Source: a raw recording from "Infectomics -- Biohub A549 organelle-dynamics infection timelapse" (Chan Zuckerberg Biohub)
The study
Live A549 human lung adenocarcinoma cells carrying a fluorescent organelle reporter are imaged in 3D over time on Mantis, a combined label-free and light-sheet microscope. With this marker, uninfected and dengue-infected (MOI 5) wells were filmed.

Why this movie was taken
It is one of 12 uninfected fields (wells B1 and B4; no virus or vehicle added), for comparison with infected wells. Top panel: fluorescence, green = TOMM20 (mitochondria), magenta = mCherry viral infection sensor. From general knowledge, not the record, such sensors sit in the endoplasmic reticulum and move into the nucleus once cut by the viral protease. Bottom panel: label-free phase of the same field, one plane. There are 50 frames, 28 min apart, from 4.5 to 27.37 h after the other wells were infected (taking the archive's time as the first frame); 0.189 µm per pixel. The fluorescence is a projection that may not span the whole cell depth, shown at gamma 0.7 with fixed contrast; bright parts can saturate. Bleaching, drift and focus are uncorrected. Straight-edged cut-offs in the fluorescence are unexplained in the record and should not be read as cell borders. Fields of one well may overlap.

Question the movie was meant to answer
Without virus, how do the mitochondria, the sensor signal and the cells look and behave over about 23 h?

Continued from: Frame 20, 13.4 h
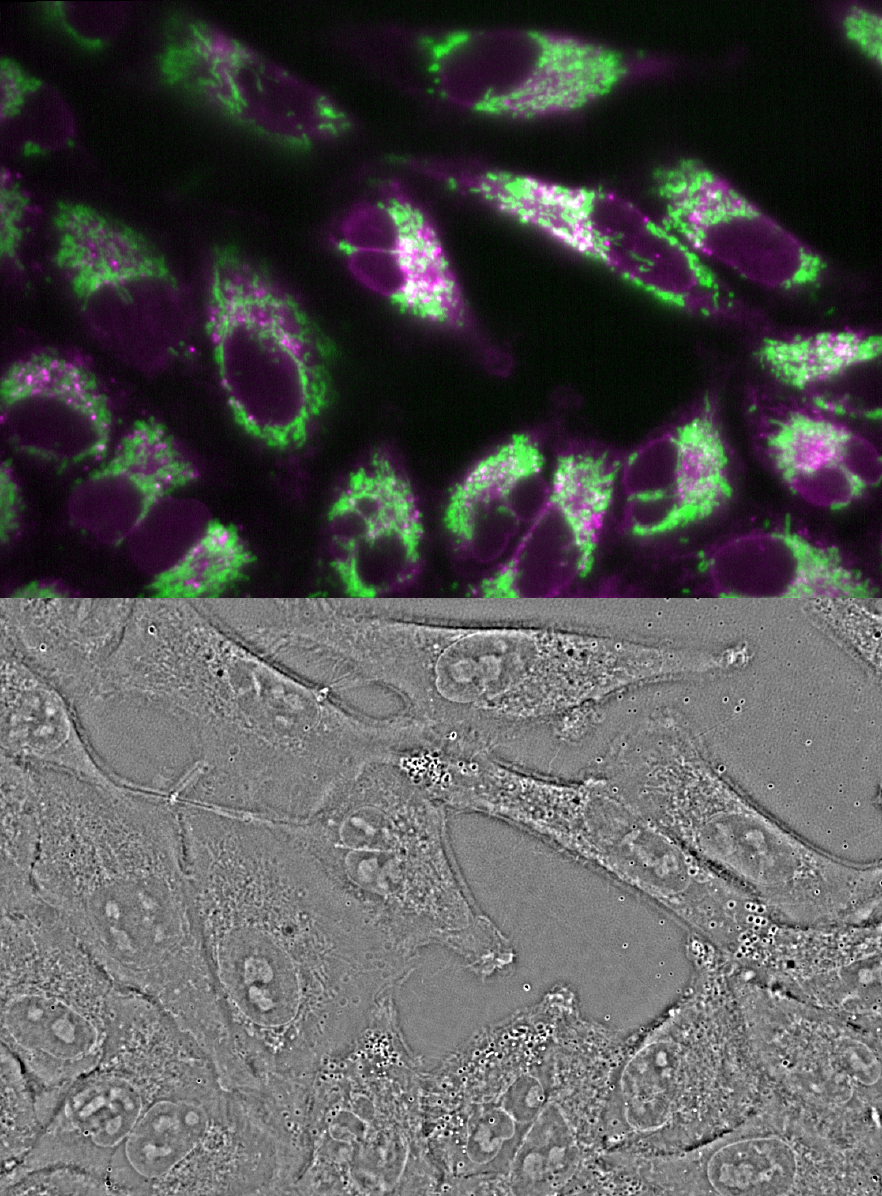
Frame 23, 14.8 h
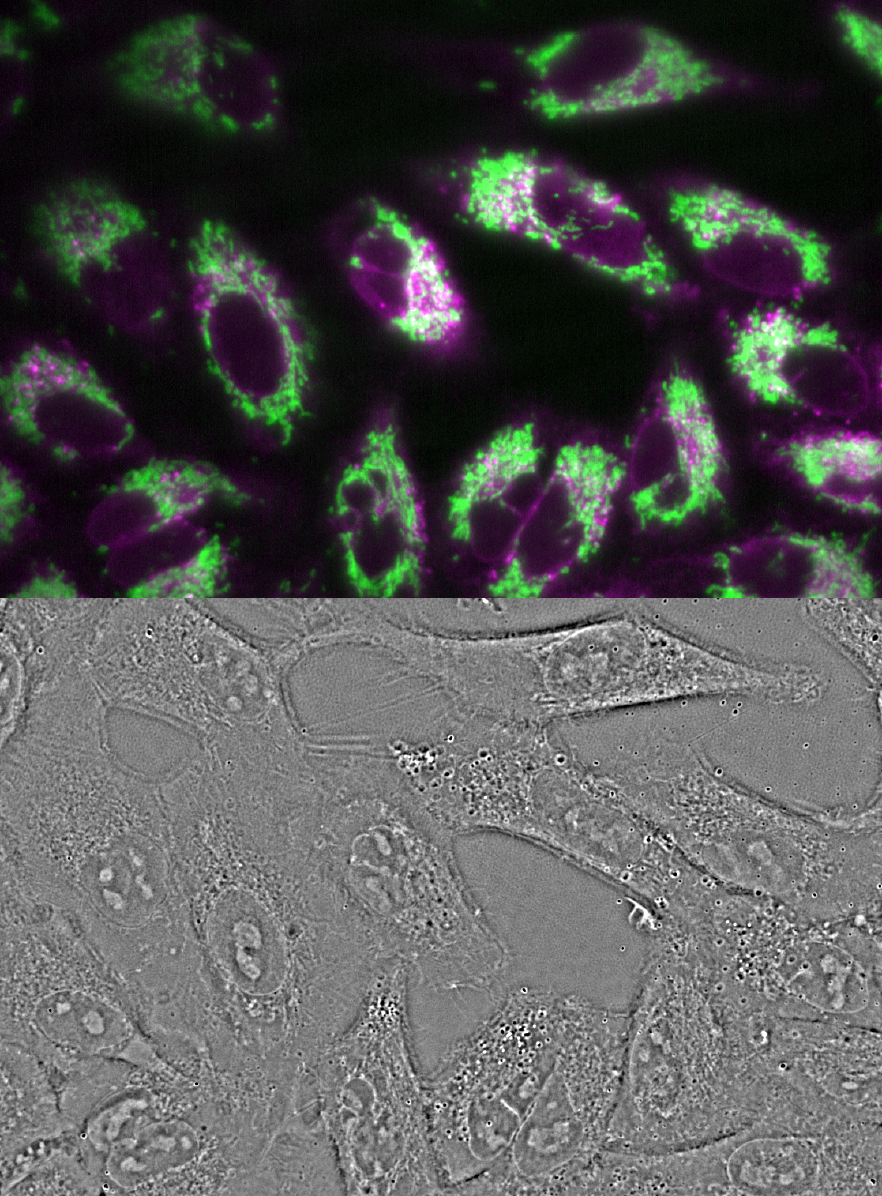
The bridge between the latest pair of daughters is no longer visible. It was still a stretched thread at 14.3 h but is gone by 14.8 h, as its left end retreats toward the field edge. Abscission roughly three hours after furrowing fits, though rupture or concealment under spreading neighbours remains possible. The right daughter withdraws its narrow process within about 28 min and replaces it with a broad, thin lamella. Its mitochondria and sensor puncta gather beside the nuclear compartments, which remain separate.

The upper cell keeps its reversed polarity, carrying its nucleus about 18 µm rightward behind the mitochondria. The upper-left cell moves the other way, so the hole between them widens and is strung with retraction fibres.

The spindle cell shortens and broadens: its nucleus advances about 13 µm toward its mitochondria, whose narrow file becomes a wide cluster, leaving fibres beyond the tip. The third chain cell's nucleus hardly moves while mitochondria arch around it, suggesting weaker polarity. Nuclei stay dim in sensor, consistent with uncut protein.

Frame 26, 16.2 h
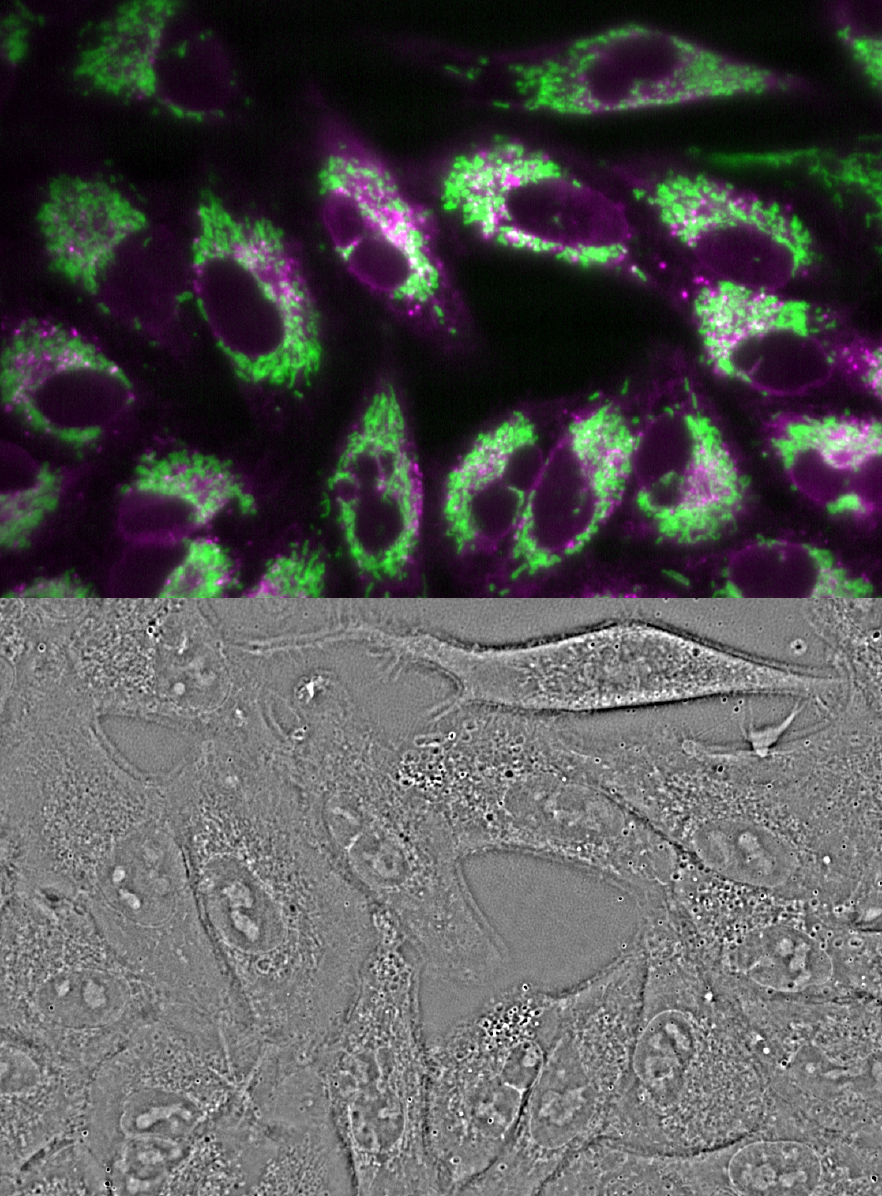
The open space at the upper right is being reoccupied by a cell that spreads in from the right edge. Its front first ruffles, then becomes a broad, thin lamella below the upper cell, and long mitochondrial filaments line up along its advancing side within about an hour, probably carried on microtubules.

The upper cell becomes thicker and bright-edged, pulls its broad tail into a narrow strand, and carries its nucleus about 6 µm further right. Its mitochondria now flank the nucleus on both sides, so its polarity is weakening. Tail retraction explains this, though early mitotic rounding is possible; the nuclear outline is less distinct in phase, but mitochondria are still excluded.

The right daughter lengthens and pushes a lamella into the hole it had bordered, drawing its compact organelle cluster into a file. Mitochondria persist between its nuclear compartments, again favouring a true cytoplasmic cleft.

The spindle cell withdraws most mitochondria from its trailing end, leaving scattered sensor puncta there. The cell right of the central gap redraws its mitochondria around the nucleus, while sensor still fills its gap-facing tip. Nuclei stay dim in sensor.

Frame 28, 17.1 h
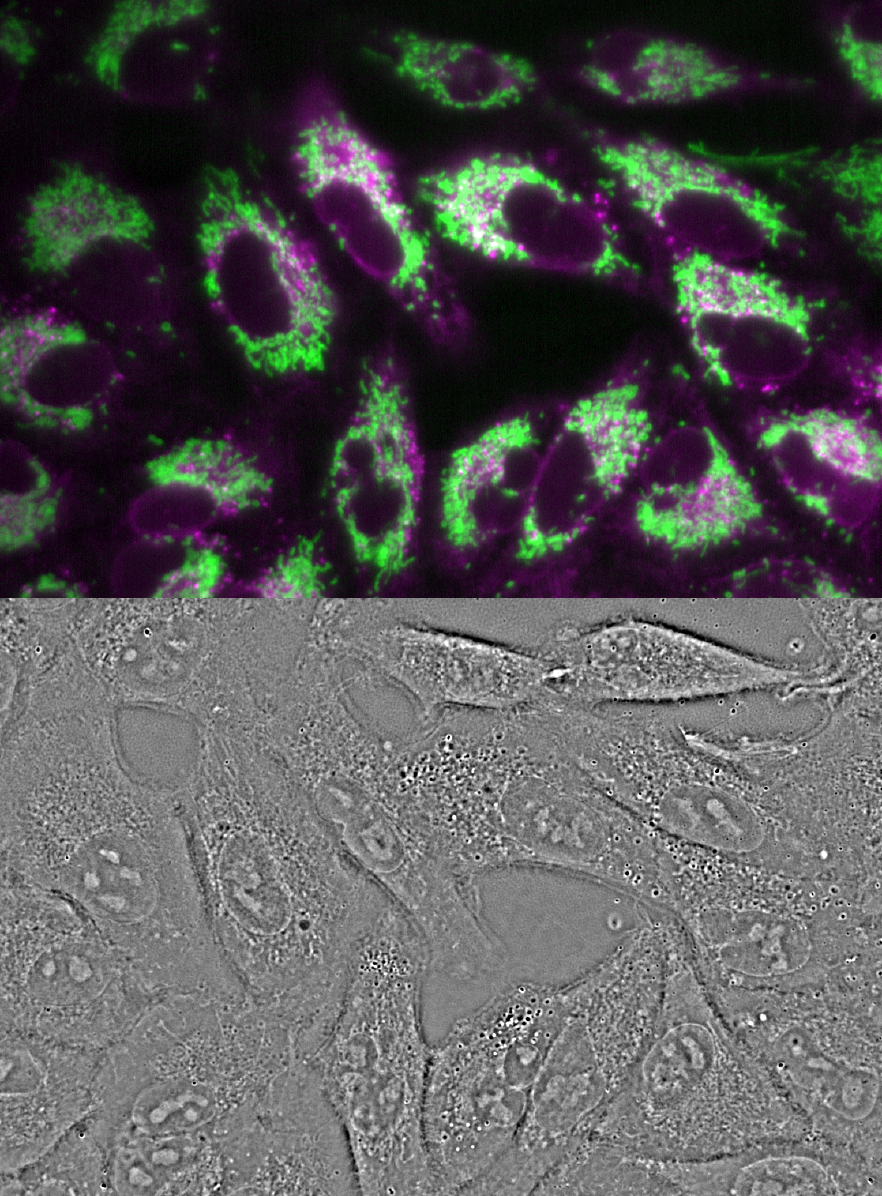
The upper cell divides, so its thickening at 16.2 h was preparation for mitosis or its early stages, not just tail retraction. Within 28 min it had drawn in both processes, rounded up on straight retraction fibres and furrowed across its former long axis, with dim, punctate mitochondria scattered through both halves. By 17.1 h two daughters have re-spread into tapered shapes, joined by a bright spot that is probably the midbody. The right daughter reaches back to the mother's former tip, so residual adhesions and retraction fibres probably guide respreading. Its mitochondria already lie away from the bridge, with the nucleus nearer its sister; the left daughter's surround its nucleus.

In the older right daughter, mitochondria leave the cleft and the nuclear area looks like one continuous, waisted body. This favours a lobed nucleus over the separate nuclei I had leaned toward, though overlapping nuclei are not excluded. Its sensor-containing lamella still runs ahead of the mitochondria into the gap.

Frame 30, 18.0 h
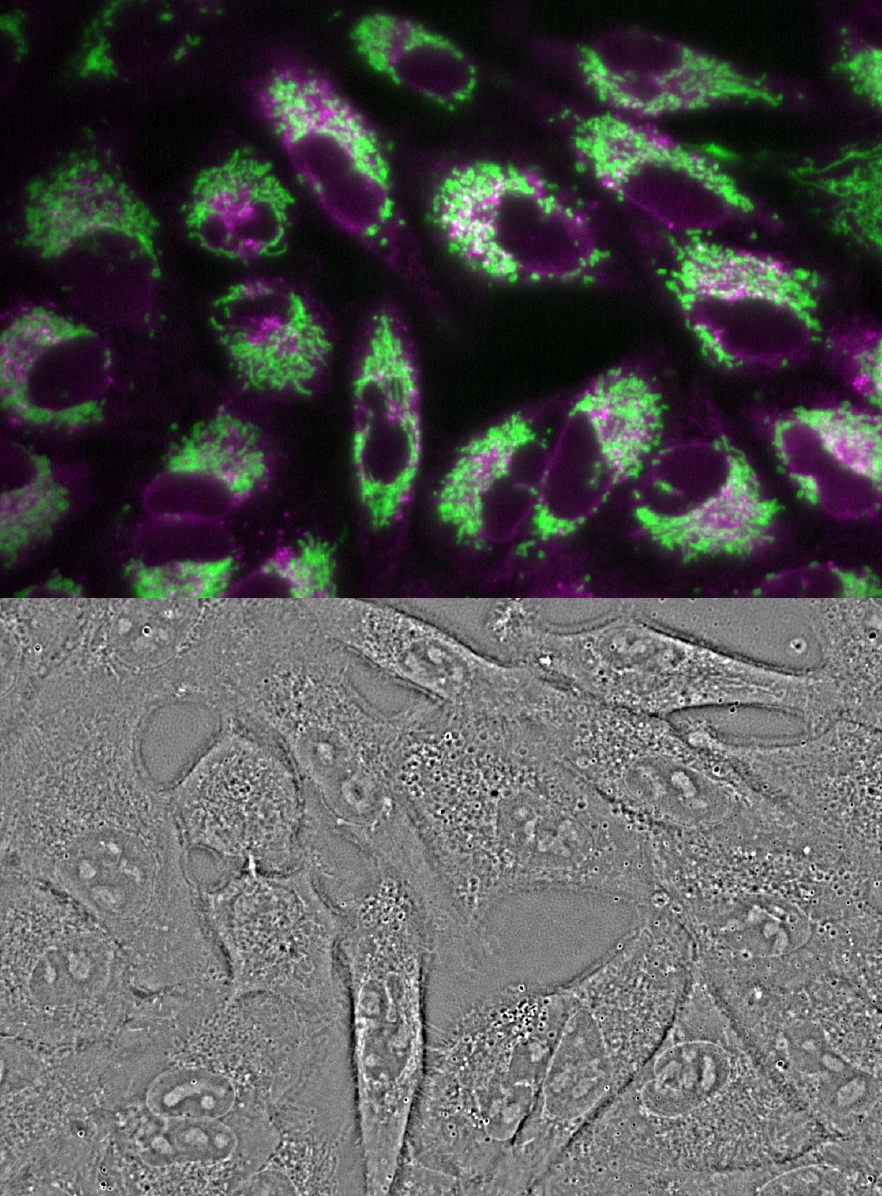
Another cell divides: the flat cell left of the older right daughter. By 17.6 h it has rounded up on straight retraction fibres, and a thin dark bar across its middle excludes both mitochondria and sensor, as expected of a metaphase plate seen edge-on. By 18.0 h two daughters lie along the mother's former long axis, joined at a bright midbody-like spot, so chromosome separation and furrowing fit within about 28 min.

Mitochondria, short and scattered at 17.6 h, are already longer filaments, probably refusing, and mostly lie away from the bridge. The daughters hold sensor signal within about 20% of each other, unlike the uneven earlier division, with the clusters perhaps gathered at the centrosomes. Their re-forming nuclei look dark, so passing through mitosis did not leave obvious mCherry inside them.

The upper pair flattens, regains clear nucleoli and moves apart; its bridge lengthens, then becomes hard to trace, so abscission is unproven. Below, the cell left of the central gap narrows and thickens, with mitochondria still surrounding an intact nuclear area; it may simply be elongating.

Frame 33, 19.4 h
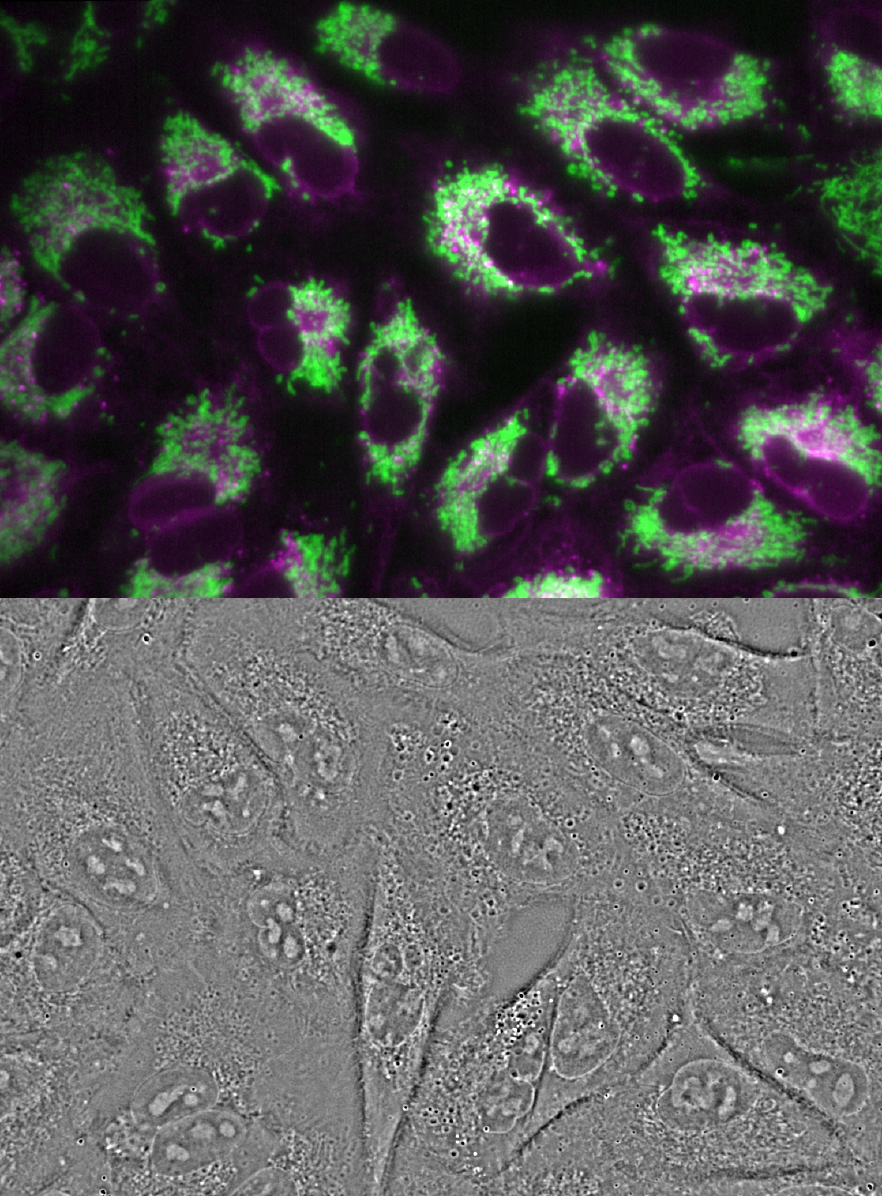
The newest daughters return to interphase and polarise. Within 28 min both have flattened and show clear nucleoli, and the empty patches left by mitotic rounding are soon covered. The upper daughter moves away from its sister, mitochondria on its far side. In the lower one, mitochondria radiate around a compact sensor cluster beside a lobed nucleus, supporting my guess that organelles gather at the centrosome. A bright spot near the lower daughter may be the midbody, so abscission is unproven. Both nuclei stay dim in sensor.

The narrow cell left of the central gap does not round up over 1.4 h; mitochondria still thread between its nuclear compartments, which favours elongation over mitosis. The central gap shrinks from both sides as thin lamellae advance, with mitochondria remaining near the nuclei, so thin protrusions do most of the covering.

The right cell of the upper pair carries its nucleus about 10 µm away from its sister, while its lower neighbour's nucleus slides the opposite way.

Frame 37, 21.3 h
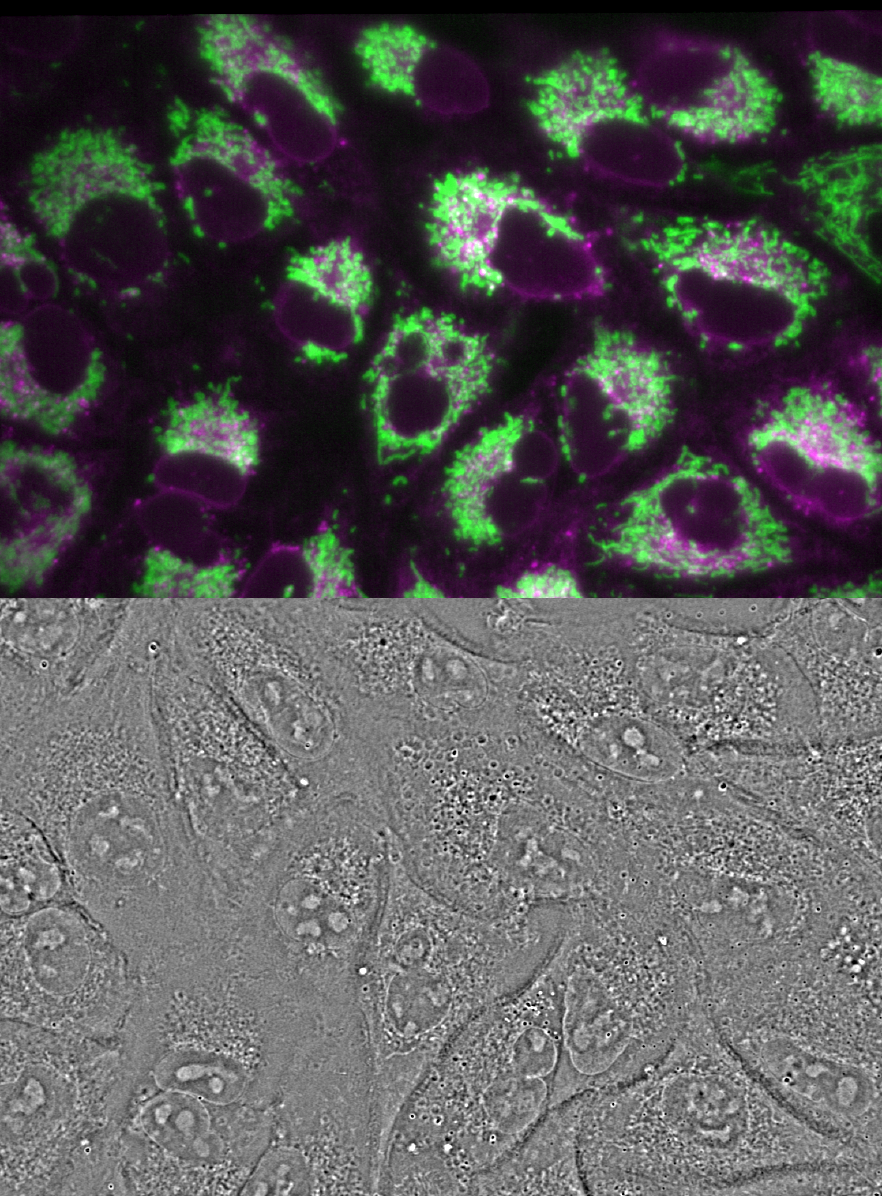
The cells turn the thinning cover into a nearly continuous sheet: spreading neighbours all but close the central gap and fill the narrow wedge at upper right. The narrow cell left of the gap does much of the closing. It broadens steadily toward the space, and its mitochondrial domain widens from about 14 to 20 µm as the meshwork loosens, so its earlier narrowing was shape change, not approaching mitosis. Its mitochondria encircle one large dark area and two small ones. These are not new: sensor already outlined one large and smaller compartments in this cell at 12.9 h, before it narrowed, so they are stable. In phase, the large one and at least one small one look nuclear, which favours a fragmented or deeply lobed nucleus; the third could be a long-lived vacuole.

In the lower recent daughter, the lobed nucleus becomes a rounder body, probably through continued post-mitotic remodelling, while mitochondria shift from beside it to above it. In the lower-right cell, mitochondria climb around a nearly stationary nucleus until they ring it, suggesting weakened polarity as neighbours crowd it. No cell divides, and nuclei remain dim in sensor.

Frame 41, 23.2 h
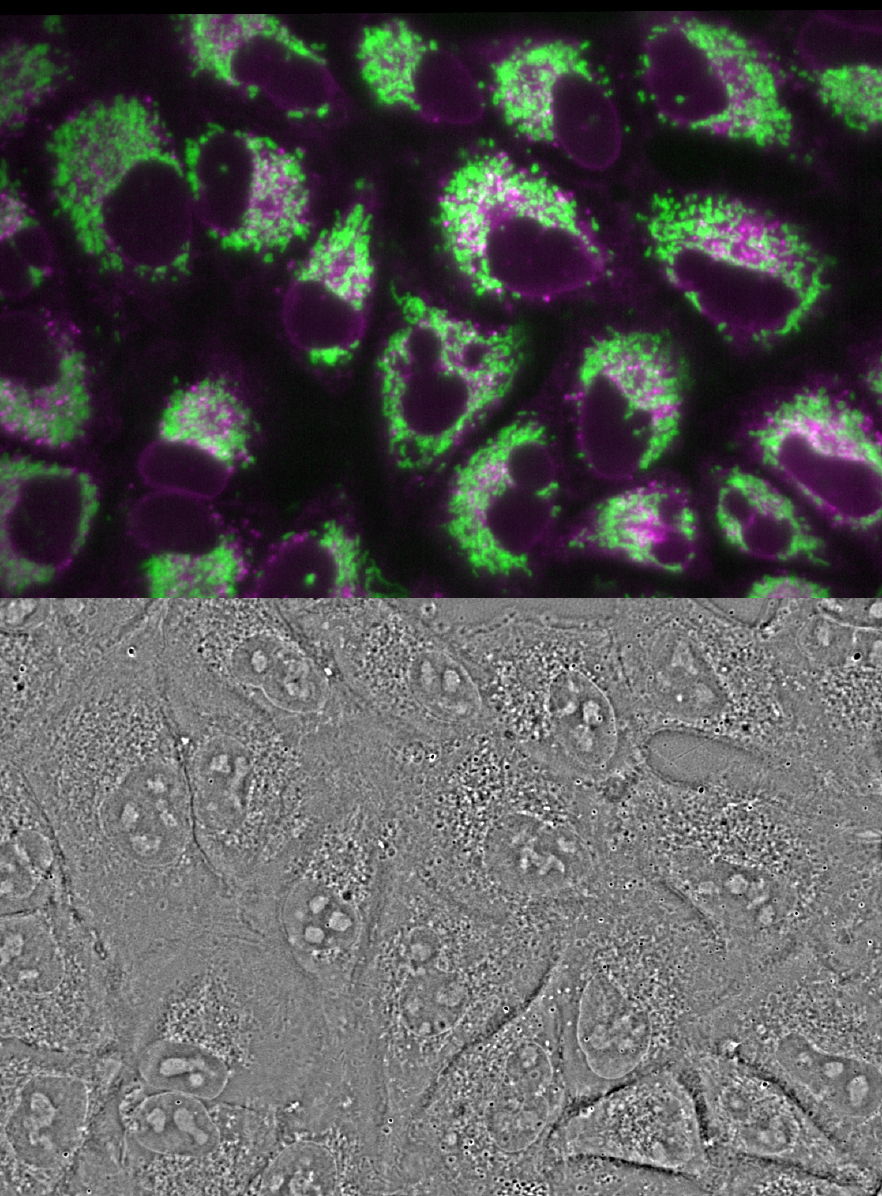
The cell whose mitochondria had ringed its nucleus at 21.3 h divides, so that ring was probably preparation for mitosis and not polarity lost to crowding, as I suggested. By 21.8 h it has rounded up, its longer mitochondria have become short and scattered, and a bar that looks like an edge-on metaphase plate crosses its middle. By 22.2 h it has split across that plate. An hour later both daughters remain thick-edged and polygonal, flattening more slowly than the 18 h pair, perhaps because neighbours leave them little room. The left daughter holds about 1.4 times its sister's sensor signal at 22.2 h and 1.7 times at 23.2 h, against 1.2 and 1.4 times for TOMM20, so it is partly just the larger cell; the re-forming nuclei stay dim. Another cell, cut by the lower field edge, also rounds up at 21.8 h and is two thick-edged bodies at 22.2 h, probably a second division.

The sheet I called nearly continuous reopens at upper right. The cell with long, filamentous mitochondria leaves the field by 22.7 h, and neighbours enclose a smooth oval hole about 20 µm long. At upper left, two cells press together, and in one of them mitochondria shift to the side away from the contact, possibly through contact-driven repolarisation.

